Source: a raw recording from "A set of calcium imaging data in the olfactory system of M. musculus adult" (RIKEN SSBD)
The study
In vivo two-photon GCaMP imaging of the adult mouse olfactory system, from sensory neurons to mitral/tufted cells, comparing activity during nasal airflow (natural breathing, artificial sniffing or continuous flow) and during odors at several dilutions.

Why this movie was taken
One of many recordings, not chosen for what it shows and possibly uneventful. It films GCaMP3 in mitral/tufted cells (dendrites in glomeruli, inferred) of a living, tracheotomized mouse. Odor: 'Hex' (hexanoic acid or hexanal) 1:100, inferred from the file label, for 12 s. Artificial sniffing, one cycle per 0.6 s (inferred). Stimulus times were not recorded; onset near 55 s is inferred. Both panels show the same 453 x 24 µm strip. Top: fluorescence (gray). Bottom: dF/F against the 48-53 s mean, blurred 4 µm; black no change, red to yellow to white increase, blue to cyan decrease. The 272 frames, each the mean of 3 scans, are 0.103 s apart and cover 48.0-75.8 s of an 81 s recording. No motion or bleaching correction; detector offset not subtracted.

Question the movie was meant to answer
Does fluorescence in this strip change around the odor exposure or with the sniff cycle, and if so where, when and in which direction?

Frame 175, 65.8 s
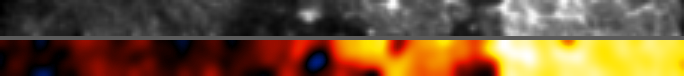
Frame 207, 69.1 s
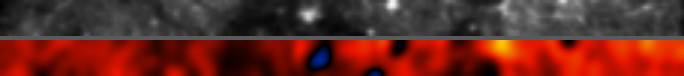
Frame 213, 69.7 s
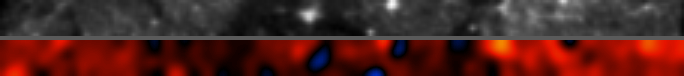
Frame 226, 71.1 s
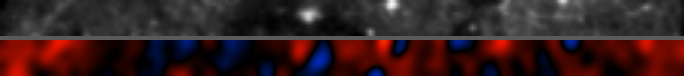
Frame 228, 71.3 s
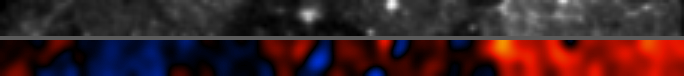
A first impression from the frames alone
Neuropil that hardly responds to odor is excited when odor ends. Seen: this stretch stays near 8% and barely pulses during odor, while the tissue on both sides responds. Its texture then brightens to about 27% near 68 s, just as the other regions lose their drive, and subsides by about 69 s. At 67.8 s its inner boundary toward the far neuropil is visible, so it is not spillover from that weaker-looking neighbor. My notes report a rise at odor end in three other trials. Inference: its output neurons may be held down by interneurons during odor and rebound on release. Alternatively its sensory neurons prefer a lower concentration, reached briefly as odor clears. The second idea predicts a matching transient at onset, which is not evident, but onset may pass through low concentrations too quickly.

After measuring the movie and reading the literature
A quiet patch brightens when odor ends
In all four repeats examined, one patch of output-neuron dendrites in a mouse's smell center changes little when an odor arrives but brightens for about two seconds just as the odor is expected to end; why it does so is not settled.

First, what could not be tested: odor duration, other dilutions, blank air, and the receptor axons and interneurons. None was available, so the cause stays open. A test I ran for the cause also weakened when I checked it.

What is seen is firm. One stretch of dendritic neuropil, about 55 um wide, stays at 9-23% during the odor and hardly follows the sniff cycle, while tissue on both sides responds and pulses strongly. About 12 s after odor onset it brightens to 30-45% for about two seconds, then returns to baseline. This occurs in 4 of 4 trials, all from one field, one mouse and one dose, and every one of the 11 event frames in each trial exceeds the earlier plateau maximum. In trial 7, and slightly in trial 6, the stretch already creeps upward before offset, so it is not wholly flat.

It is not movement, focus or a flash: the bright spot beside it is steady in brightness and place across the event, and image gradients explain 1-4% of the change. It is not spillover, because the neighbours are starting to fall. It is in the gray panel, so the dF/F calculation did not create it, and it lasts many averaged frames.

The reader offered rebound from inhibition, or a preference for low concentrations met as odor clears. I asked whether the structures that light up at offset had dipped at onset. A first test said yes in 4 of 4 trials. But that template carries a negative imprint of scattered light from strong neighbours. Templates built differently give values from -0.047 to +0.026 of baseline without a texture correction, and event-bearing pixels fall below baseline in only two trials, with one template. What survives is weaker: those pixels rise less at onset than their surroundings in 4 of 4 trials, so there is no onset response of comparable size. That leans towards release from inhibition, about 45%, over clearing odor, about 40%. Odor onset may be too abrupt to show a low-dose response, and the event is larger in the two trials where the strongest glomerulus decays more slowly.

The phenomenon is known. Rebound excitation of mitral/tufted glomeruli after suppression during odor is reported in awake mice (PMC13066794), and OFF responses in 2% of responding glomerular regions (PMC3578271). Non-monotonic glomeruli supply the rival (PMC11908152). What is left is one repeatable example with long odor and artificial sniffing. The source paper could not be read, so whether it plots this trace is unknown.

Next: view other dilutions and blank trials of the field. An on-response at higher dilution favours the low-dose account; an event in blanks means airflow.

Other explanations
1. Low or falling concentration drives a sensitive glomerulus that responds little at full dose (non-monotonic tuning), possibly through the same inhibition: about 40%. For: neighbours decay over 1-3 s, so odor may linger; the event is larger in trials 6 and 7, where the right glomerulus decays more slowly (n = 4); such glomeruli are common. Against: no onset transient, though onset may be too fast; little sniff locking.
2. Receptor neurons blocked or inhibited at high dose and recovering: about 7%. Not testable here.
3. Airflow or valve change at offset: about 6%. Not excluded as a flow-driven neural response, since no blank exists; not an optical flash, since the bright spot is +6 to +8% before and during.
4. Focus change, motion or spillover: about 2%. Neighbours fall while it rises; spot moves 0.4 px or less between 65-66.7 s and the event.

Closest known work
Nearest: PMC13066794 (passages read): two-photon of mitral/tufted glomerular dendrites in awake Thy1-GCaMP6f mice; OFF responses anticorrelated with ON, and rebound excitation of glomeruli after suppression during odor. Same compartment and phenomenon. What differs here: 12 s pulses, inferred artificial sniffing, tracheotomized mouse, GCaMP3, and a glomerulus with little response during odor. Left as new: only this instance.
PMC3578271 (passages read): OFF responses in 3% of juxtaglomerular cells and 2% of glomerular regions, locked to offset over three durations; synthetic dye.
PMC4219419 (passages read): occasional mitral off-responses, none in almost 1000 tufted cell-odor pairs.
PMC11908152 (passages read): non-monotonic M/T glomeruli from interglomerular inhibition; offset not treated.
PMC6397952 (abstract and passages read): M/T cells preferring concentration decrements.
PMC8059884 (passages read): M/T suppression mostly matched in glutamate input.
PMC8127944 (passages read): cites rebound in tufted cells.
PMC5719977 (passages read): nothing on this.

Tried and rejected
Withdrawn on re-check: the claim of hidden onset suppression with gradual recovery, because it depends on the template. Rejected as causes of the offset event: motion (gradients explain 1-4% of its texture; spot steady), global brightness, spillover. Could the processing make it? The 3-scan averages are 0.103 s long and the event spans about 20 of them; it is in the unsubtracted gray panel, so the dF/F step is not its source; no repeated frames; the excerpt starts and ends well away from it. Light smoothing and gamma can alter its size, not its presence. There is a 1-1.4 px slow drift between baseline and odor in trials 6, 7 and 10 (less in 9), which weakens the onset texture tests but not the offset event. Sniff phase of the event: too small and variable to read. Image-registration shifts were computed but not used.

